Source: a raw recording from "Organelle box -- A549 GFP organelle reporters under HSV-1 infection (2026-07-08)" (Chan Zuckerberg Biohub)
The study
Live A549 human lung adenocarcinoma cells, each well carrying one GFP-tagged organelle marker, are left uninfected or given mCherry-tagged herpes simplex virus 1 (HSV-1) at MOI 3 and imaged on a spinning-disk confocal.

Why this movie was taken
It is one of 32 infected fields (wells B3, C3) filmed with this marker, alongside 18 uninfected fields (A3, D3), to record organelles, cell shape, virus signal and nuclei together. It was not chosen for what it shows and may be uneventful. Top left: GFP-tagged TOMM70, mitochondrial outer membrane, a maximum projection that may not span the whole cell depth. Top right: label-free phase, one plane. Bottom left: the virus's mCherry, which fills infected cells, one plane. Bottom right: Hoechst (DNA), one plane. Seven frames, at 0, 3, 6, 9, 12, 15 and 18 h after virus was added; 0.351 µm per pixel. Cells can move, divide or detach unseen between frames. Fluorescence is reduced in size, with gamma 0.7 and fixed contrast; the brightest parts can saturate. Bleaching, drift and focus are uncorrected. Fields of one well may overlap and are not independent replicates.

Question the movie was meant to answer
What, if anything, changes in the mitochondrial marker, cell shape, virus signal and nuclei over 18 h after virus is added?

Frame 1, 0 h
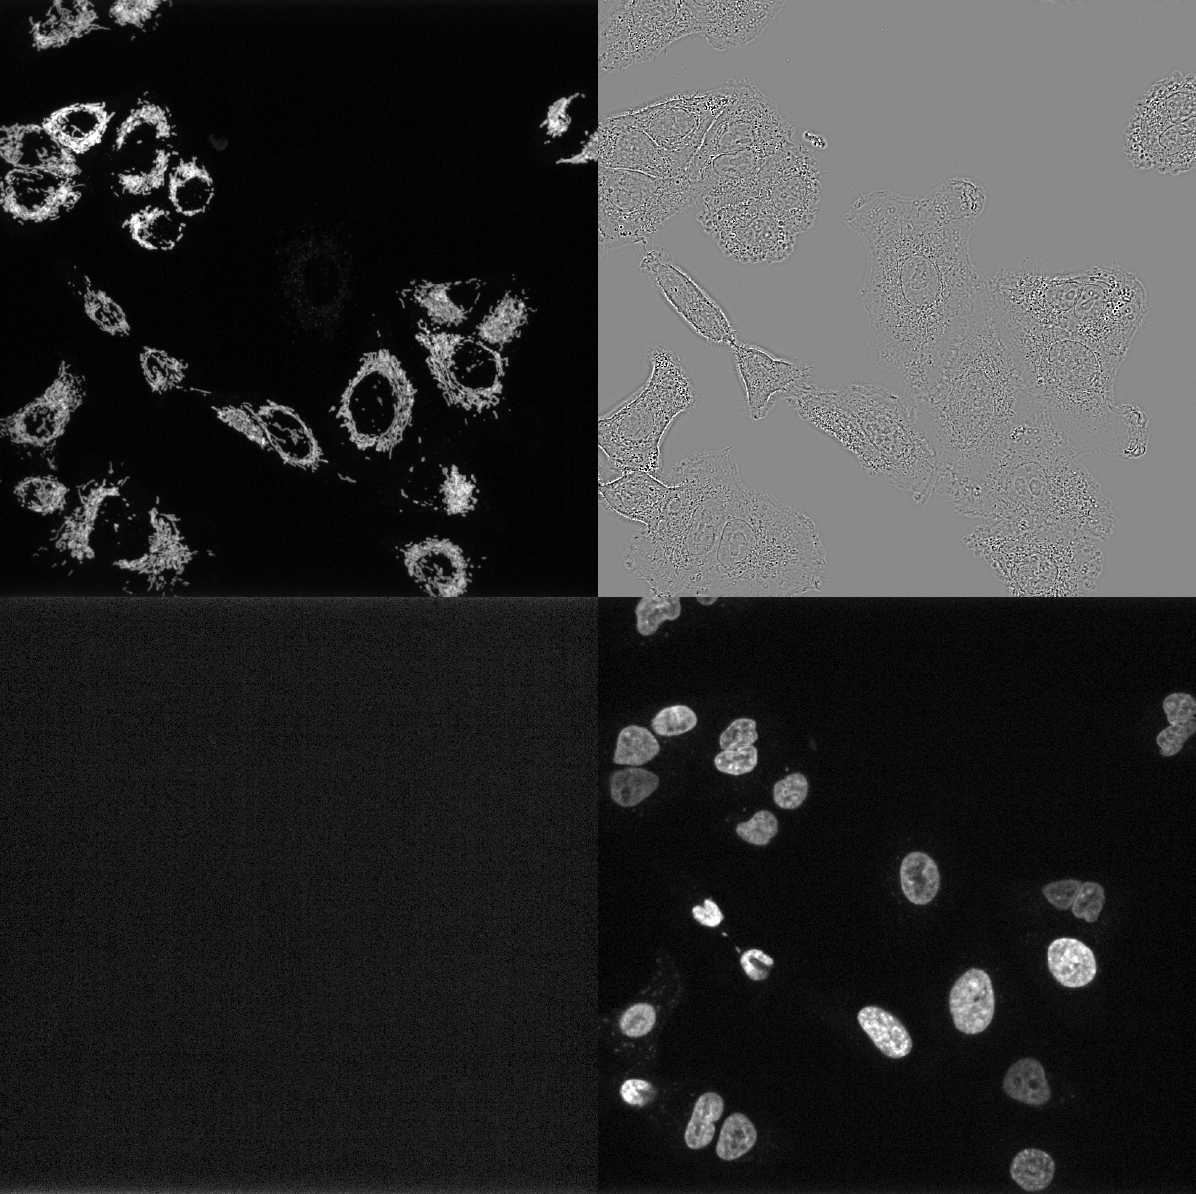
These A549 lung epithelial cells are healthy, spread and still dividing, and none yet shows viral gene expression: mCherry is at background throughout, as expected before incoming genomes could be transcribed and the reporter made. TOMM70, an outer-membrane receptor that passes chaperone-bound precursors to the import machinery and also supports MAVS antiviral signalling, outlines short rods and threads of mitochondria packed around each nucleus and thinning toward the edges. One well-spread central cell has almost no GFP though its nucleus looks normal, so it probably expresses little tagged protein rather than lacking mitochondria.

Hoechst shows mostly smooth oval interphase nuclei with dark nucleoli, plus several lobed or closely paired ones. Two small, compact nuclei lie in cells joined by a narrow neck, with specks of DNA between them. This is probably a late division with lagging chromatin, and each daughter already holds mitochondria.

In other work, HSV-1 capsids travel to nuclear pores and release DNA, which drives immediate-early, early and late genes, builds nuclear replication compartments that displace host chromatin, and shuts down host protein synthesis. At MOI 3 about 95% of cells should receive virus if infection is random. The experiment asks whether mitochondria, shape and nuclei change as mCherry appears.

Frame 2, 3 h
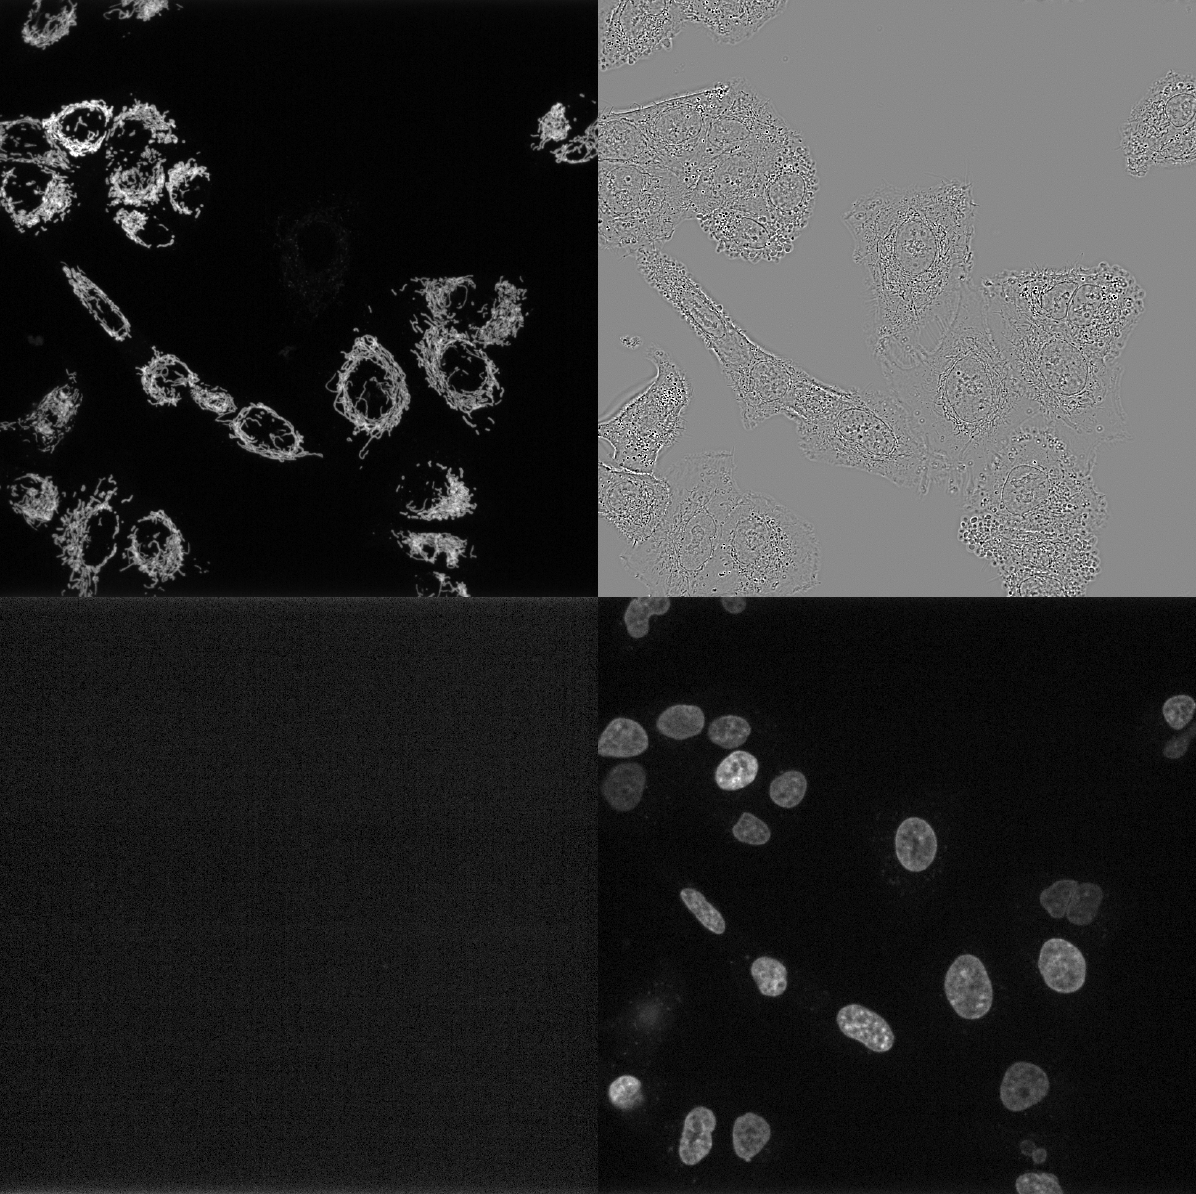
The cells remain before detectable reporter expression: mCherry is still at background, so genomes may already be in nuclei, but the frame cannot show which cells are infected. The late-division reading holds up. Both daughters' compact chromatin has opened into larger, smoother nuclei, the DNA specks between them are no longer evident, and the cells have spread and lengthened while staying in contact.

Several cells, most clearly the large right-central one, now carry longer, more continuous TOMM70-marked threads. Connected network length rose by about a third here and also rose in two other infected fields, but not in three uninfected fields over the same interval. Fusion therefore probably outweighs fission as an early response to infection, although overlapping threads can look joined. One lower cell has gained a cluster of rounded protrusions at its edge, probably blebs, and small DNA bodies beside its nucleus could be micronuclei or fragments.

Most nuclei keep their shape and chromatin texture, with no clear replication compartments. Hoechst dims in uninfected fields too, so its broad fall here does not show chromatin loss.

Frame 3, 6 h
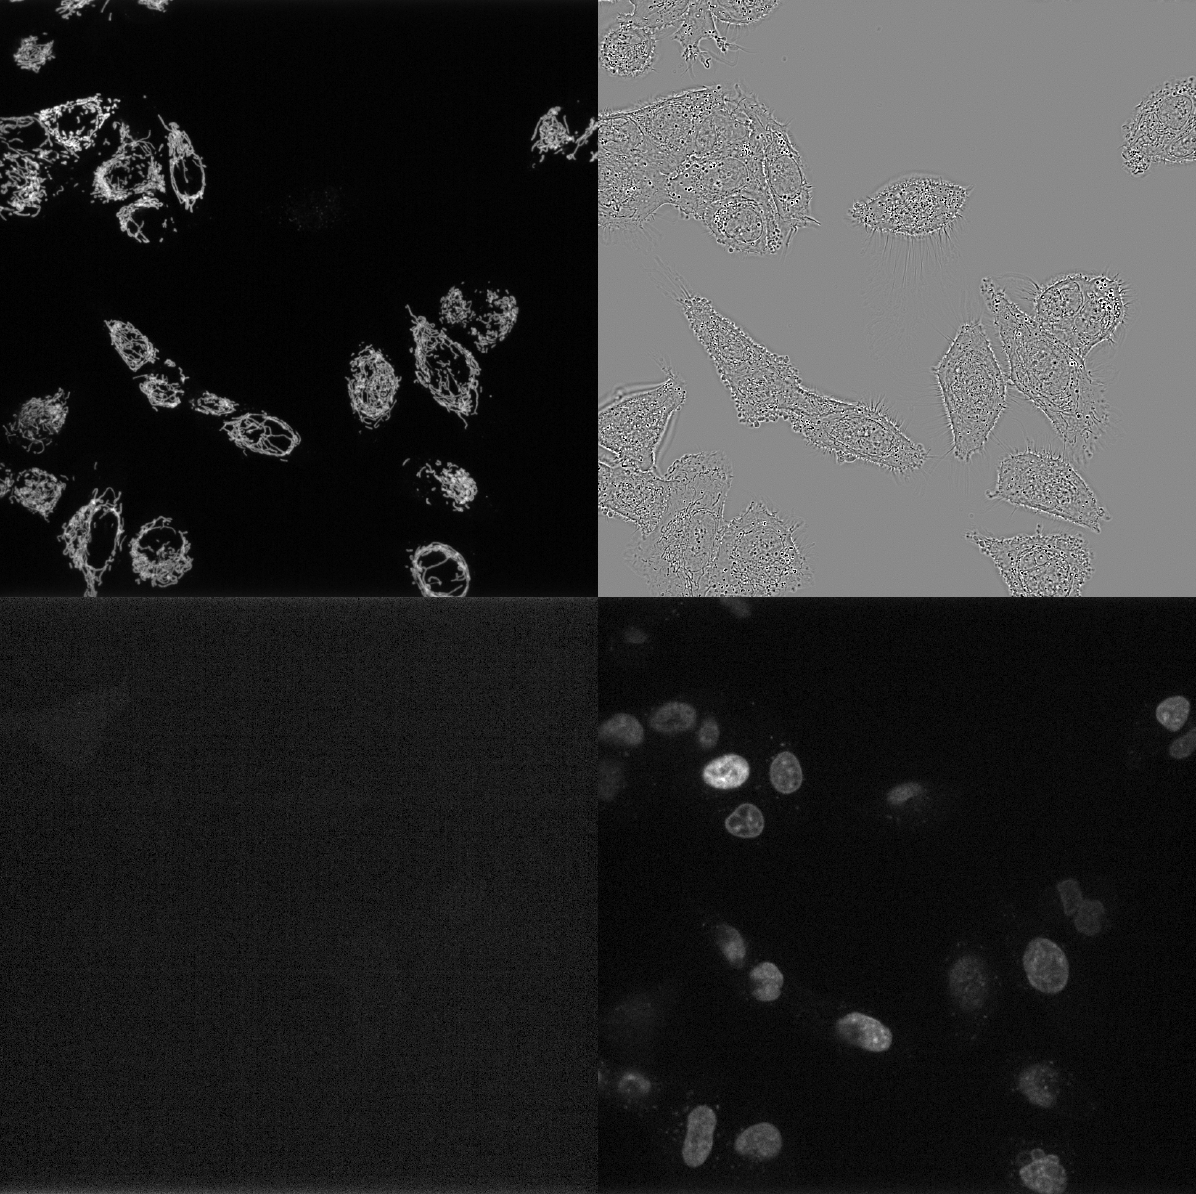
Viral gene expression is becoming detectable in this field: faint, diffuse mCherry fills one flat cell in the upper-left cluster, and an upper-right cell, the low-GFP cell and the right-central cell are only just above background. This is a lower limit on infection, because the reporter must accumulate before it is seen. One nucleus low in the upper-left cluster has already drawn its chromatin into a rim and strands around dark pockets, consistent with early replication compartments, while its cell shows no measurable mCherry.

Cell shape changes more widely. The spread low-GFP cell has pulled into a narrow spindle, leaving fine retraction fibres, and several neighbours have narrowed, opening gaps. Cells cover about 45% of the field, down from 53% at 3 h; two other infected fields also lost cover while three uninfected ones gained it, so infection probably drives this retraction, through actin contraction or weaker adhesion. As cells thicken, some nuclei probably leave the single Hoechst plane, so their blur and dimming need not mean DNA loss.

TOMM70 shows no shared response: some cells keep long threads, mitochondria in the retracting right-central cell pack together, and the upper-right pair holds shorter pieces. The lower cell's rounded protrusions are largely gone, so they were probably reversible.

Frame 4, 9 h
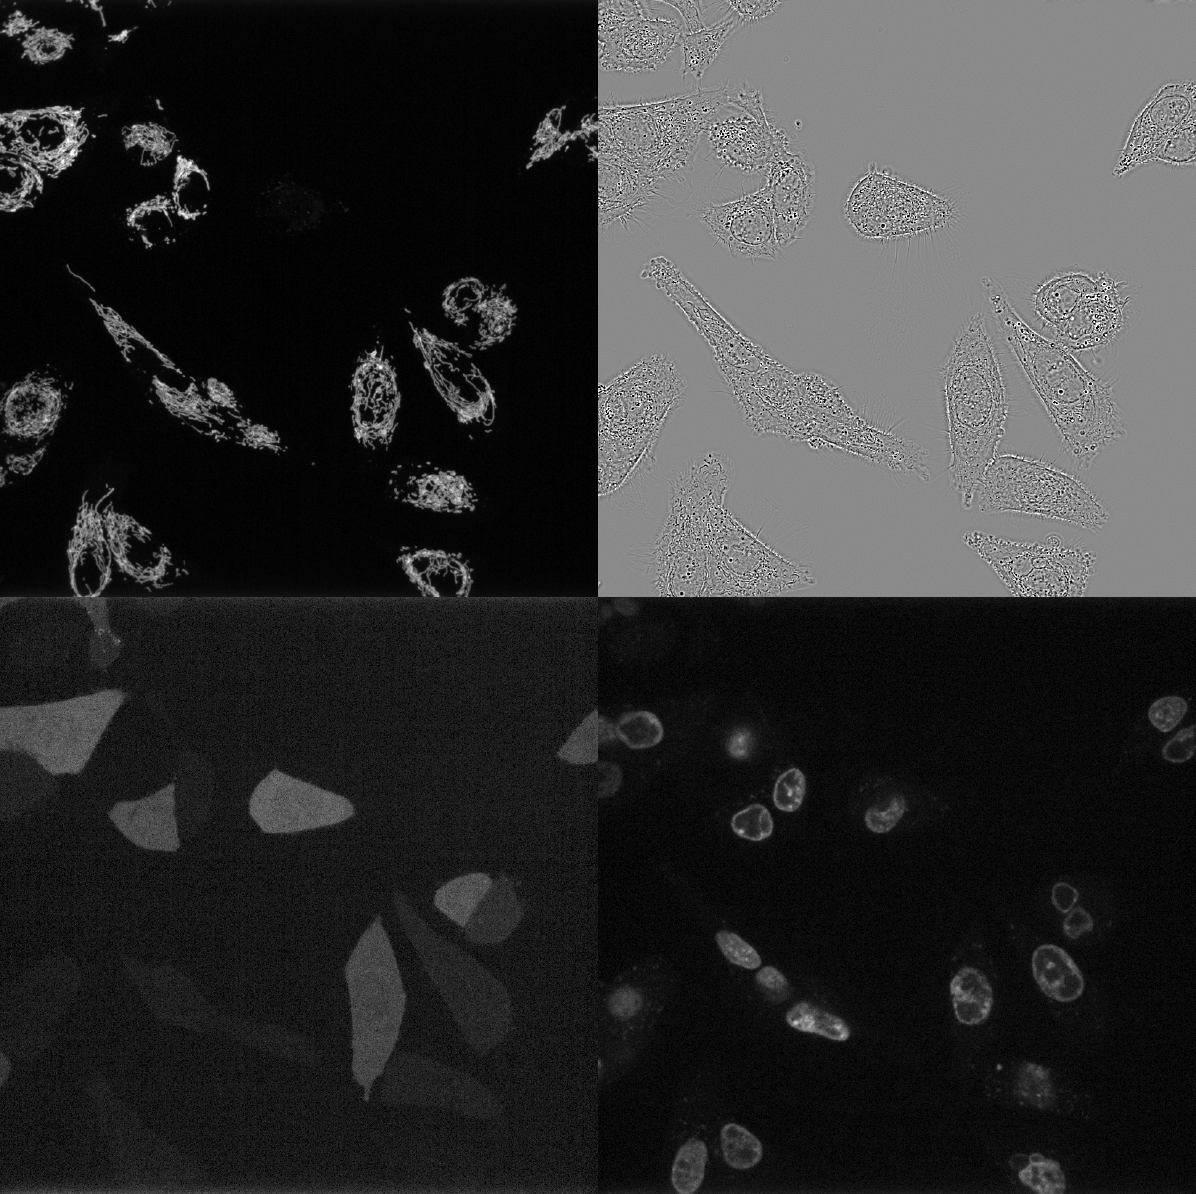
Viral gene expression is now widespread but uneven: the upper-left cell that led at 6 h is much brighter, several others have joined it, many are faint and a few remain near background. Differences in genome number, entry time or cell state probably set this spread; in other work, cell-cycle position, motility and local density help predict which cells express HSV-1 genes (PMC5676043). The low-GFP spindle and its retracting right-central neighbour are both now strongly mCherry-positive, making a viral contribution to their narrowing more plausible. The low-GFP cell is now teardrop-shaped, with fewer retraction fibres.

Nuclei are also reorganising. Several have sharp Hoechst rims around dark interiors, including the upper-left nucleus with dark pockets at 6 h. No such rims appeared in three uninfected fields, so replication compartments pushing host chromatin outward are the likely cause, though better focus may sharpen them. Some lie in faintly mCherry-positive cells, so reporter brightness does not track nuclear remodelling.

Mitochondria still form threads even in bright cells, with no general fragmentation. In the stretched central chain of three cells, made of the two daughters and their lower neighbour, threads align along the lengthening bodies, probably following microtubules. The nuclei of the lower two cells have closed from about 39 to 21 µm apart. The lower-right cell keeps short pieces.

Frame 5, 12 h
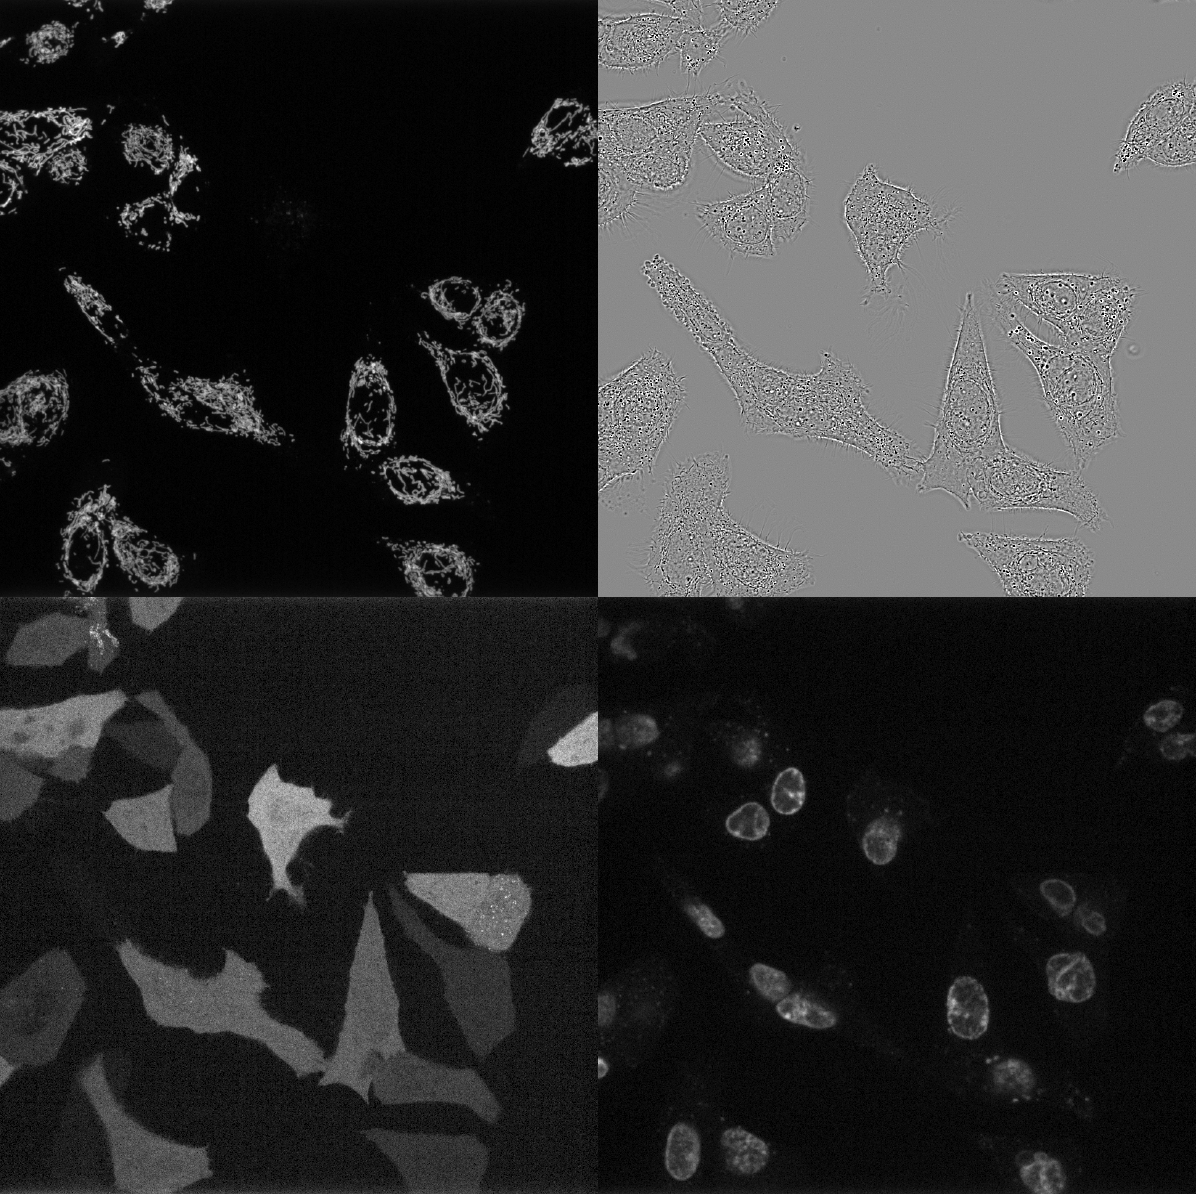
Viral gene expression has spread to most cells: mCherry has risen in nearly all of them, including many that were faint at 9 h. In the stretched central chain, the lower two cells may have fused. Their nuclei, separate at 0–6 h, now touch within one body whose strongly increased mCherry is even from end to end, with no visible border in phase or reporter. Close overlap cannot be excluded. The upper daughter stays near background, so its cytoplasm remains separate. Bright puncta in one upper-right cell, and persisting in one small upper-left cell, may be reporter held in lysosomes or aggregates.

Infected cells are not simply retracting. The right-central spindle has broadened into a triangle, the rounded upper-right pair has flattened, and the low-GFP cell has extended new branching protrusions. This qualifies the earlier retraction reading: adhesion and actin remain dynamic in strongly mCherry-positive cells.

Mitochondria stay gathered around nuclei as cytoplasm extends beyond them, most clearly in the triangular cell. TOMM70 marks shorter pieces in both the upper daughter and the two-nucleus body, perhaps through more fission, but threads persist elsewhere. Several nuclei keep peripheral chromatin and dark interiors, consistent with continuing replication, and one lower-left nucleus has gone from a rim to coarse clumps; none is clearly fragmenting.

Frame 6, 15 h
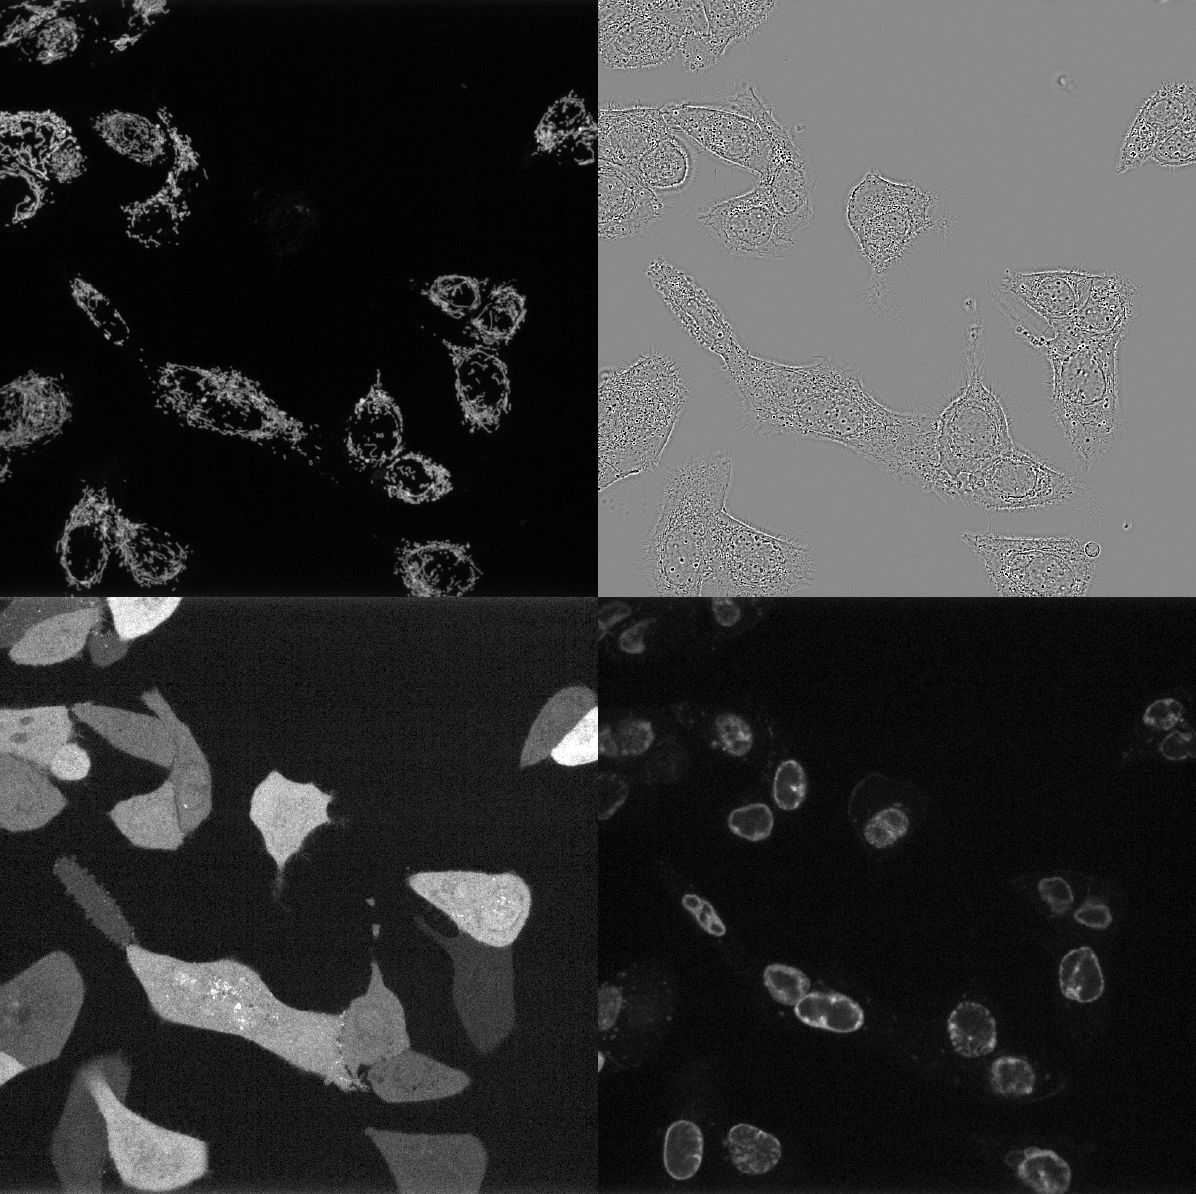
Infection is moving deeper into its productive phase: mCherry rises again in most cells, and the upper stretched cell, near background at 12 h, is now faintly positive. It was probably infected but slow, or infected late. Its nucleus already has a chromatin rim around dark cavities, as do the touching nuclei of the two-nucleus body below it. More nuclei show rims now than at 12 h, consistent with growing replication compartments, though focus may contribute.

That two-nucleus body now carries reporter puncta clustered around its nuclei, probably lysosomes or aggregates. The sharp mCherry step at its upper end shows that the upper cell has not joined it. In the upper-right pair, mCherry has nearly evened out because the dimmer cell has caught up and slightly passed its partner; this looks more like matched expression than fusion.

Several cells are contracting again. The triangular cell has pulled in its tip, leaving beads of cytoplasm, and its nucleus has rounded; the low-GFP cell has lost most branches, and a small upper-left cell has balled up and brightened, partly because it is thicker. TOMM70 marks shorter pieces in the contracted triangular cell and the upper stretched cell, while the upper-right pair and the cell below it keep threads, so fragmentation remains local.

